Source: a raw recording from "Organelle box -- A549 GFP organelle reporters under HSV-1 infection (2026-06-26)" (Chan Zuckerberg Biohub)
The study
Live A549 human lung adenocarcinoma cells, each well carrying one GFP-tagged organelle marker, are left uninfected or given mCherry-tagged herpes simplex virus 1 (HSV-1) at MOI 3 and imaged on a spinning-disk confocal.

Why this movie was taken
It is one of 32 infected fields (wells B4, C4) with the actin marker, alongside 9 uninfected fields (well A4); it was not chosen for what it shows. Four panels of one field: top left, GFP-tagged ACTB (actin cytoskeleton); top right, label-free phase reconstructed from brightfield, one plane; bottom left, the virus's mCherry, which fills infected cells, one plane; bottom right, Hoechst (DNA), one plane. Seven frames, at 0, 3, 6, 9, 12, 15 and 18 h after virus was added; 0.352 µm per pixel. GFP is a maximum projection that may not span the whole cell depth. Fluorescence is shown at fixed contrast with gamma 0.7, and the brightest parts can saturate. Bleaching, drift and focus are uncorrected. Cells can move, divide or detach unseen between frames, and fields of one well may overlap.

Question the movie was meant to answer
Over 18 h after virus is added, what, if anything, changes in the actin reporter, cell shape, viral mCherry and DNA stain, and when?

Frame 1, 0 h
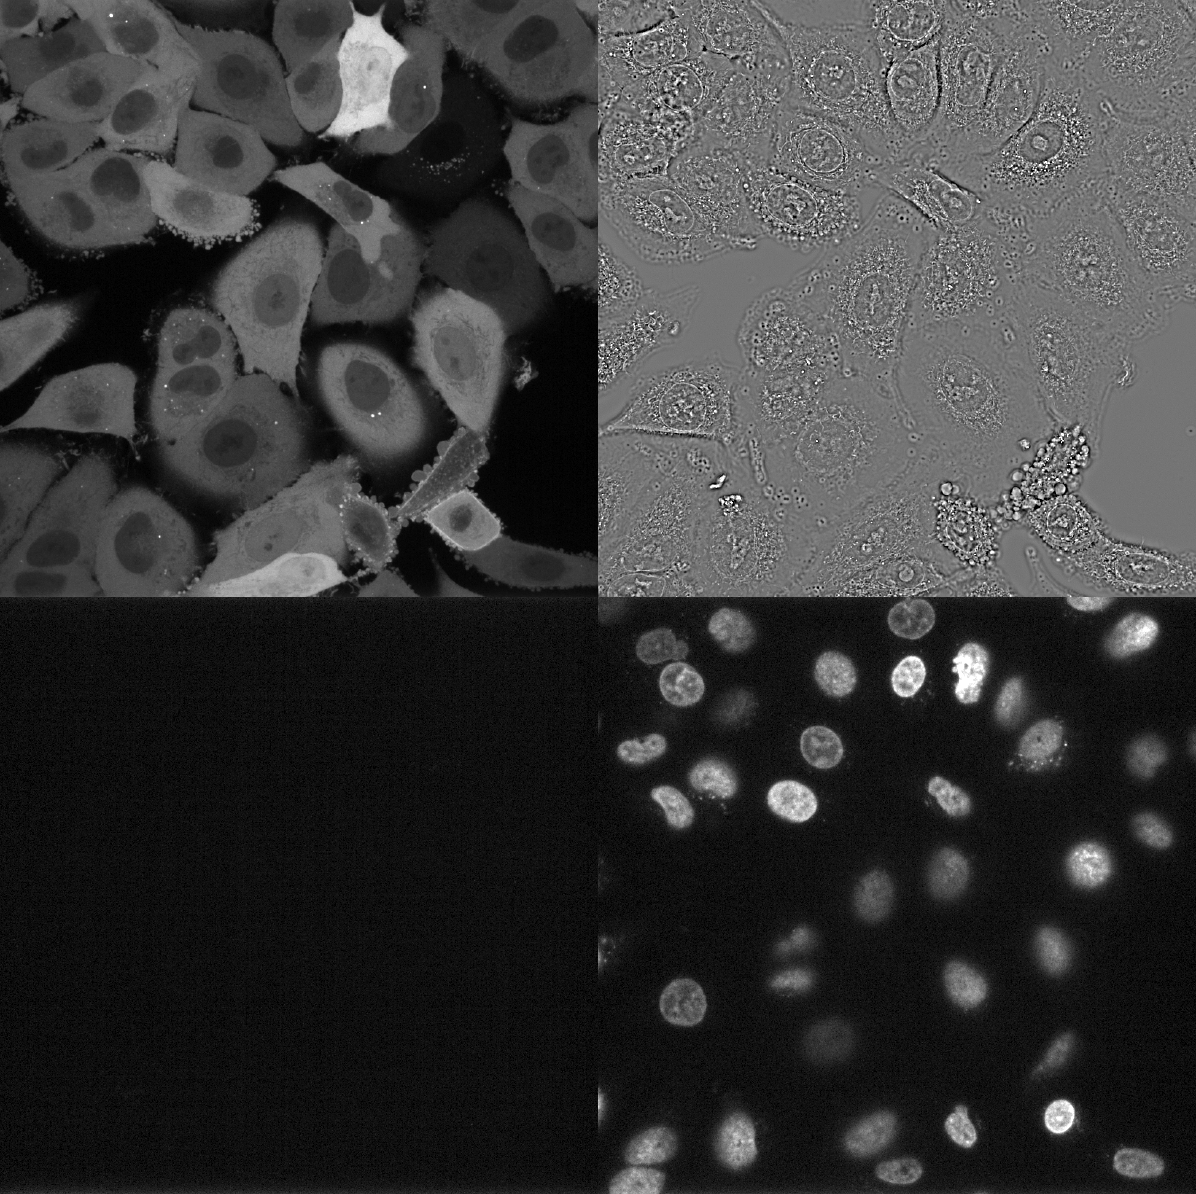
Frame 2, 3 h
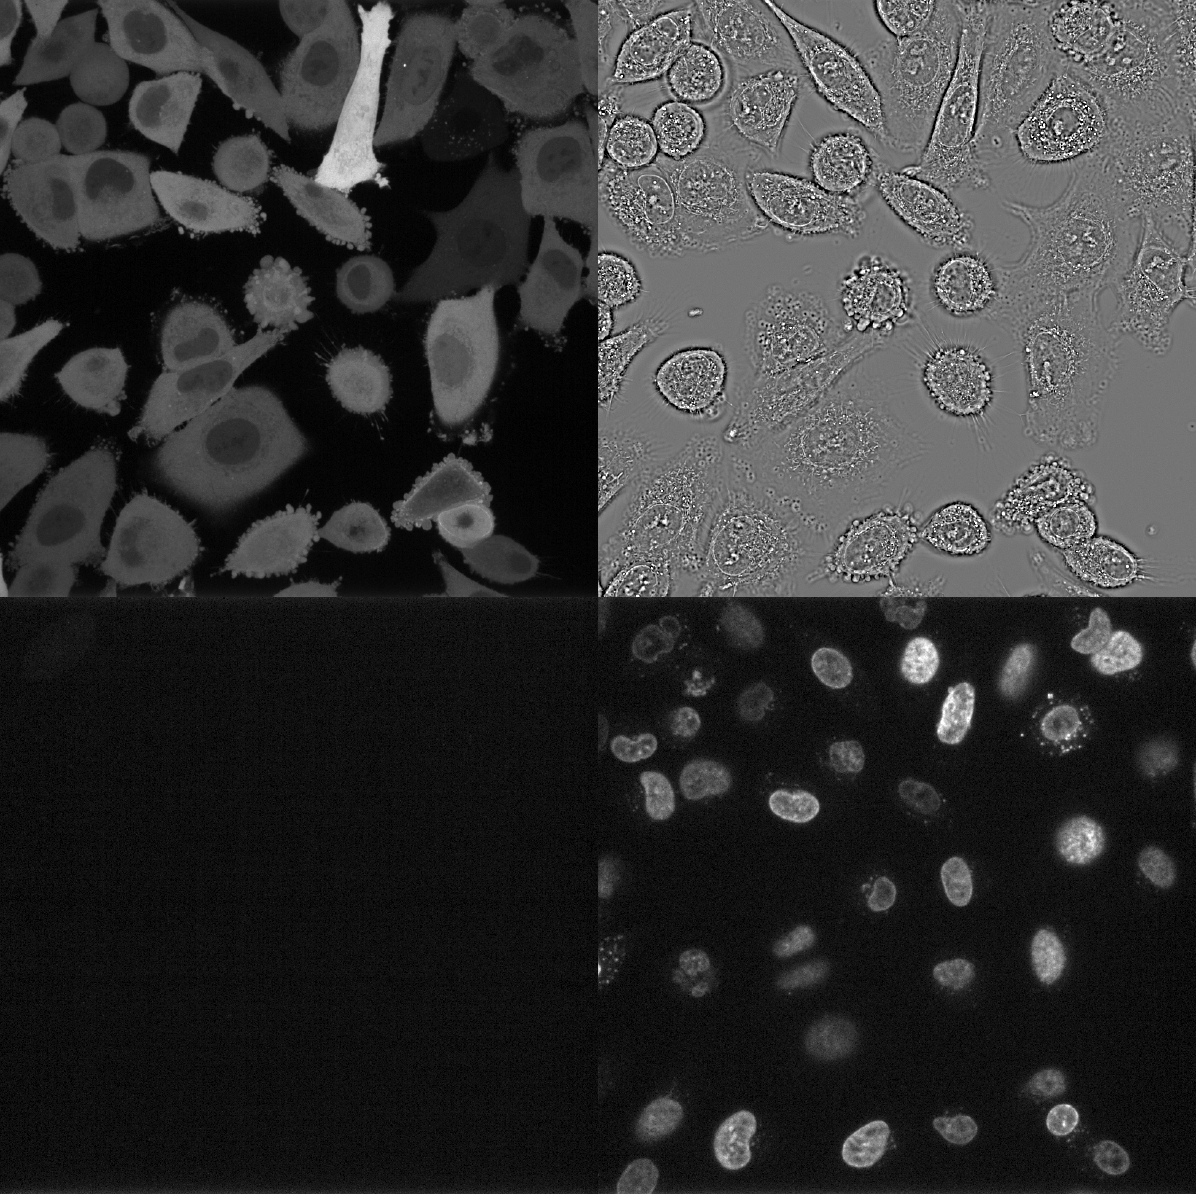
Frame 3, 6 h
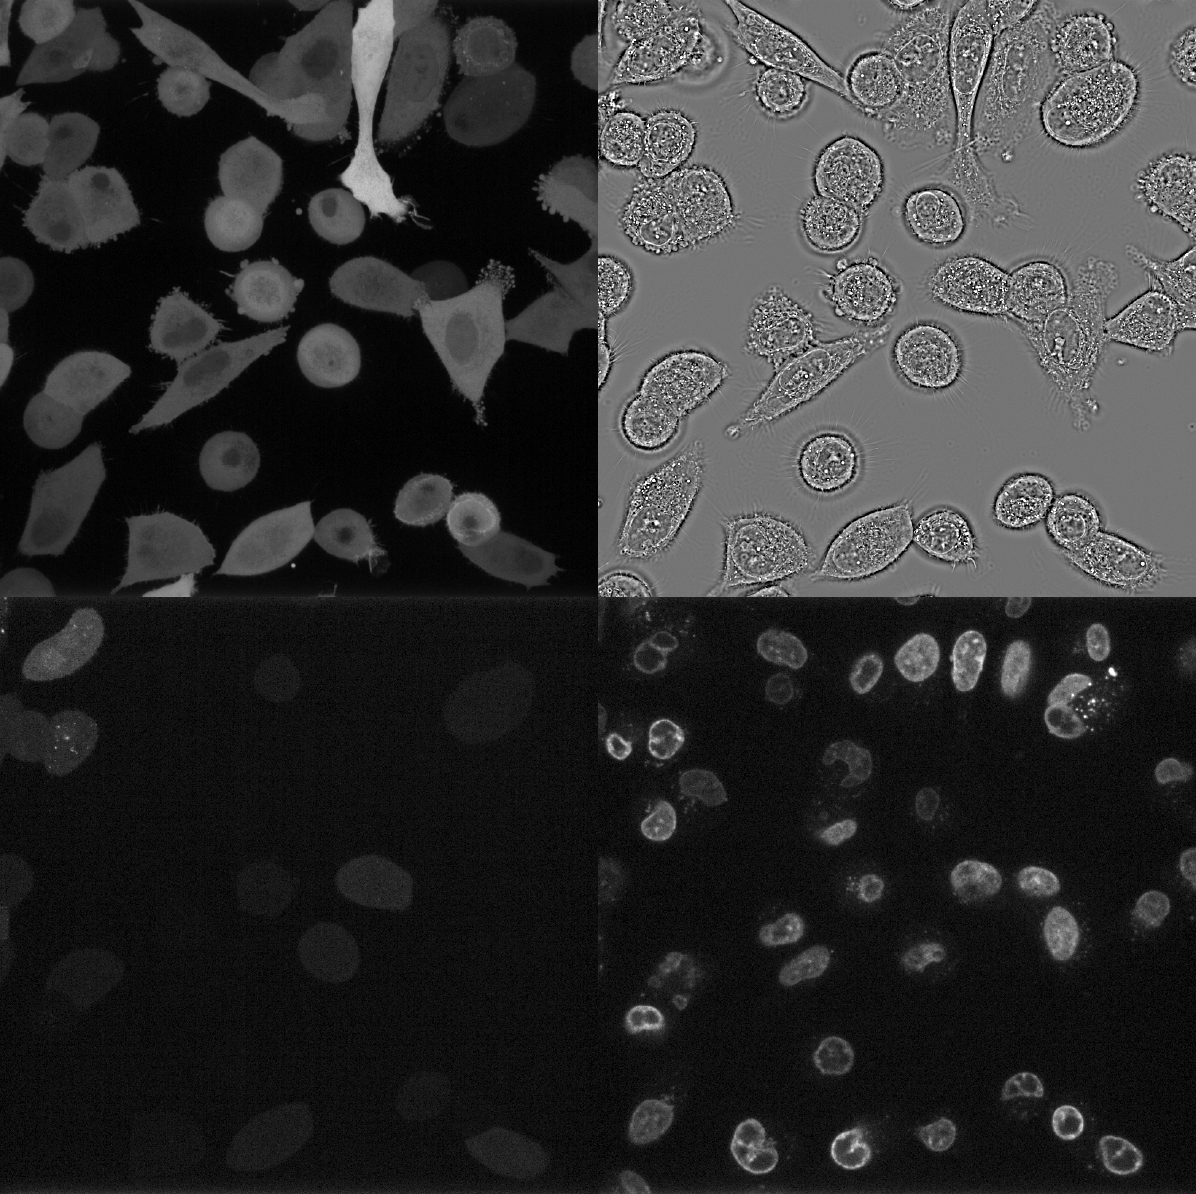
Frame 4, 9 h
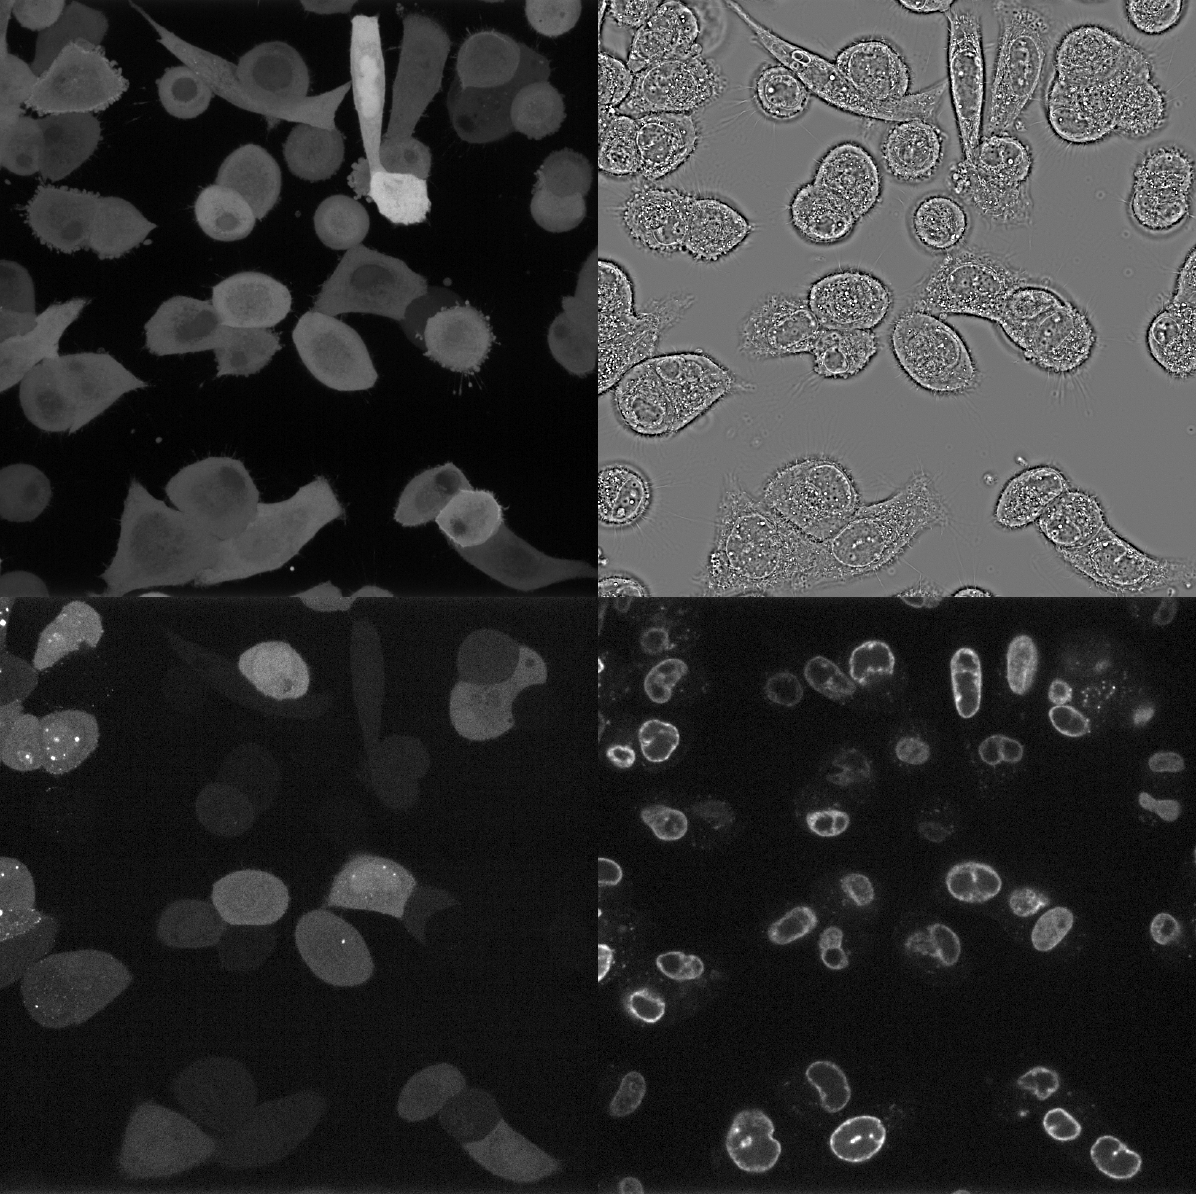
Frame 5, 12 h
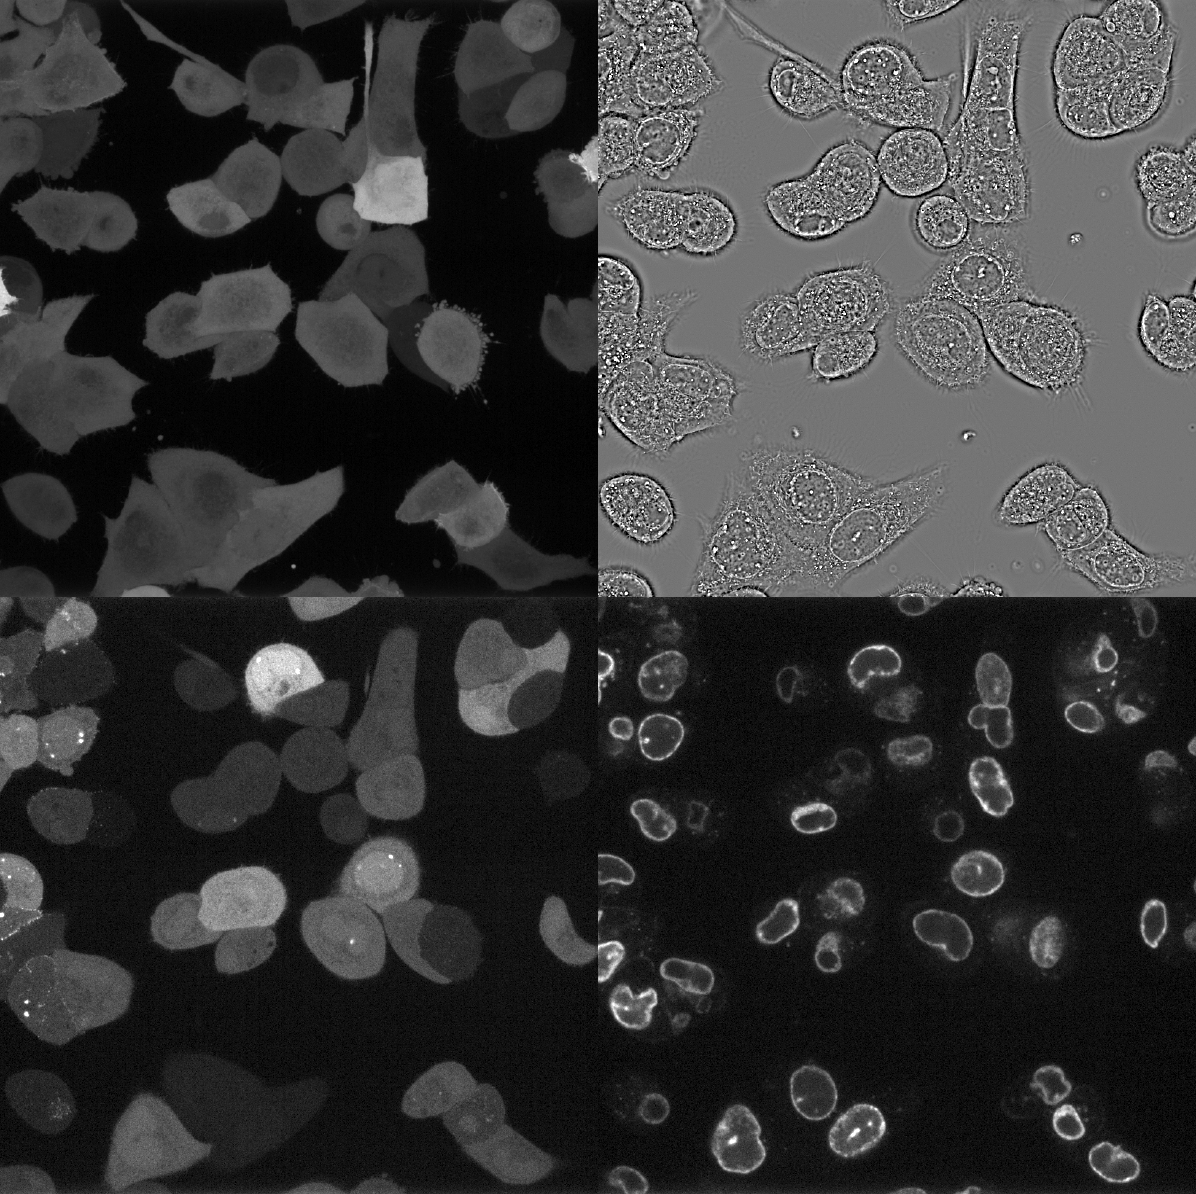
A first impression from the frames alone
Transient contraction before viral reporter, then re-spreading while the reporter rises. Seen: flat cells contract, bleb and lose neighbours by 3 h. Measured cover falls from about 77% to 60%, then 44% at 6 h, while mCherry is barely detectable in one cell at 3 h and faint in about fifteen at 6 h. From 9 h, mCherry-positive cells flatten into polygons and rejoin neighbours, and cover recovers to about 50%. Known: HSV rounding and blebbing in fibroblasts have been tied to late gene expression, so a contraction that precedes visible reporter and partly reverses is a different order. Inference: entry signalling or immediate-early proteins may loosen adhesions temporarily and the cell then compensates. Uninfected fields spread instead, but other inoculum components are not excluded.

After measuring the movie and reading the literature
Infected cells shrink early, then barely re-spread
Within six to nine hours of adding herpes virus, lung cells pull in, bleb and separate, many before the virus's red reporter is visible; some then flatten again as it brightens, but only about a fifth or less of the lost area returns.

Untested first: no mock-inoculum or inactivated-virus well exists, nor any adhesion marker, so neither the cause of the contraction nor its mechanism can be decided here.

What is seen: A549 cells draw in after virus. In main, cover falls from 77.7% to 44.0% by 6 h while nuclei stay at about 40, and cover per nucleus nearly halves (858 to 463 µm2). Across four infected fields, 128 of 159 nuclei lie in contracted surroundings at 6 h. Blebs and rounded cells are plain. All four infected fields contract; neither uninfected field does. These are three wells, so fields are not independent.

The projection could exaggerate flat-cell area, and glow does add some, but a trimmed mask and the separate phase image fall too. It did not create the contraction. It could account for some of the recovery: one control's GFP cover dips ten points and rebounds without the phase following.

The re-spreading is weaker than described. Main regains a fifth of what it lost. The 6-12 h gain includes zero in all four infected fields, the 9-12 h gain excludes it in three, and controls gain as much. Cover per nucleus hardly changes from 6 h, and phase roughness stays high. Still, some cells visibly flatten and join: three of three groups followed from 6 h were larger at 12 h. Of five followed from 9 h, four were larger at 12 h but only one at 18 h.

The simplest explanation is early infection that outruns a lagging reporter. mCherry marks 15 of 42 nuclei at 6 h, when most of the contraction is over. That does not place contraction before viral gene expression. Against a cell-by-cell viral cause, mCherry-negative nuclei were in contracted surroundings as often as positive ones, 83 of 102 against 45 of 57. Reporter lag explains this, but so would a component of the inoculum. Hoechst rims, which I first took as an earlier sign, were no commoner than mCherry at 6 h and can be sharpened by rounding itself.

The nearest paper opened is PMC5425256: vaccinia contracts cells, which then re-spread, through a named viral protein. HSV-1 rounding is familiar (PMC10317221), and one HSV imaging study skipped the first 8 h (PMC6249643). What remains new is a coarse time course in A549: early contraction, slight and uneven re-spreading. My search was limited, so I rate it a modest new case of a known response.

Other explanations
1. Inoculum, medium or handling effect without virions (about 25%). For: field-wide, no link to each cell's mCherry (83/102 against 45/57), partly reverses. Against: still growing at 3-6 h in 4 of 4 infected fields (-16.0 to -20.7 points), incomplete recovery. Not excluded.
2. Entry-only or secreted signal without viral gene expression (about 15%). Same evidence; same missing control.
3. Focus, bleaching, drift or projection as sole cause of the contraction. Against: phase and GFP agree in 4 of 4 infected fields; nuclei kept. Excluded as main cause.
4. The recovery alone reflects immigration, nuclear over-splitting or GFP-cover noise. Not excluded for the field average: nuclei counted rise 42 to 47 in main; from 6 to 12 h cover per nucleus changes +2, +6, -10, +4% in the four fields, or +10, +11, +6, +28% from the 9 h value; a control swings 10 points. Direct views and 3 of 3 followed groups support some true re-spreading.
5. Re-spreading by uninfected survivors. Against: 46 of 47 main nuclei are mCherry-positive at 12 h; local cover and mCherry correlate positively at 9 h in 3 of 4 fields (rho 0.34-0.36, p<0.05; B4_1 0.05) and weakly at 12 h (0.21-0.32, significant in 1 of 4).

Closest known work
Nearest: PMC5425256 (opened at passages): vaccinia makes HeLa cells contract and bleb, maximal about 3 h 40 min, then re-spread; needs viral F11. Same order; different virus and cell, with causal evidence that this movie lacks.
PMC6249643 (opened at passages): vaccinia contraction and recovery; HSV-1-GFP in HeLa at MOI 10, cytopathic effect from 8-10 h, sampled at 0 then 8-16 h. Volume oscillation in vaccinia, not HSV. Differs: 3-6 h not sampled, no spread-area time course in the passages read.
PMC10317221 (opened at passages): HSV-1 rounding in human fibroblasts, absent with a VP22-null virus that shuts late protein synthesis. Differs: fibroblasts, about 20 h or days, no reversal in the passages read.
PMC5850386 (review, opened at passages): alphaherpesvirus US3 and gB/myosin effects on actin; candidate mechanisms only.
PMC13431605 (abstract only): US3-dependent F-actin remodelling.
Left as new: a 3-hourly record of early contraction in HSV-1-infected A549 with slight, uneven re-spreading.

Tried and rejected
Rejected: 'Hoechst rims appear ahead of mCherry' (my first reading) fails the strict 6 h count; B4_2 cover also fell at 3 h with rim/centre unchanged (0.55, 0.56), while B4_1 rim rose (0.64, 0.79) without contraction. 'Earliest mCherry cells are the most contracted': at 3 h rho -0.01 to 0.25, all p>0.1; at 6 h only B4_2 reaches p<0.05 (0.34). Automatic group tracking returned nothing in main and few elsewhere; its C4_9 single cell shrank 719, 660, 591, 566 µm2 and its B4_2 pair went 880, 944, 861, 750 at 9-18 h. One B4_2 component that moved away was dropped. Main middle-trio membership at 6 h is uncertain, so it is used from 9 h. The dark phase-rim index was uninformative. A first script crashed.

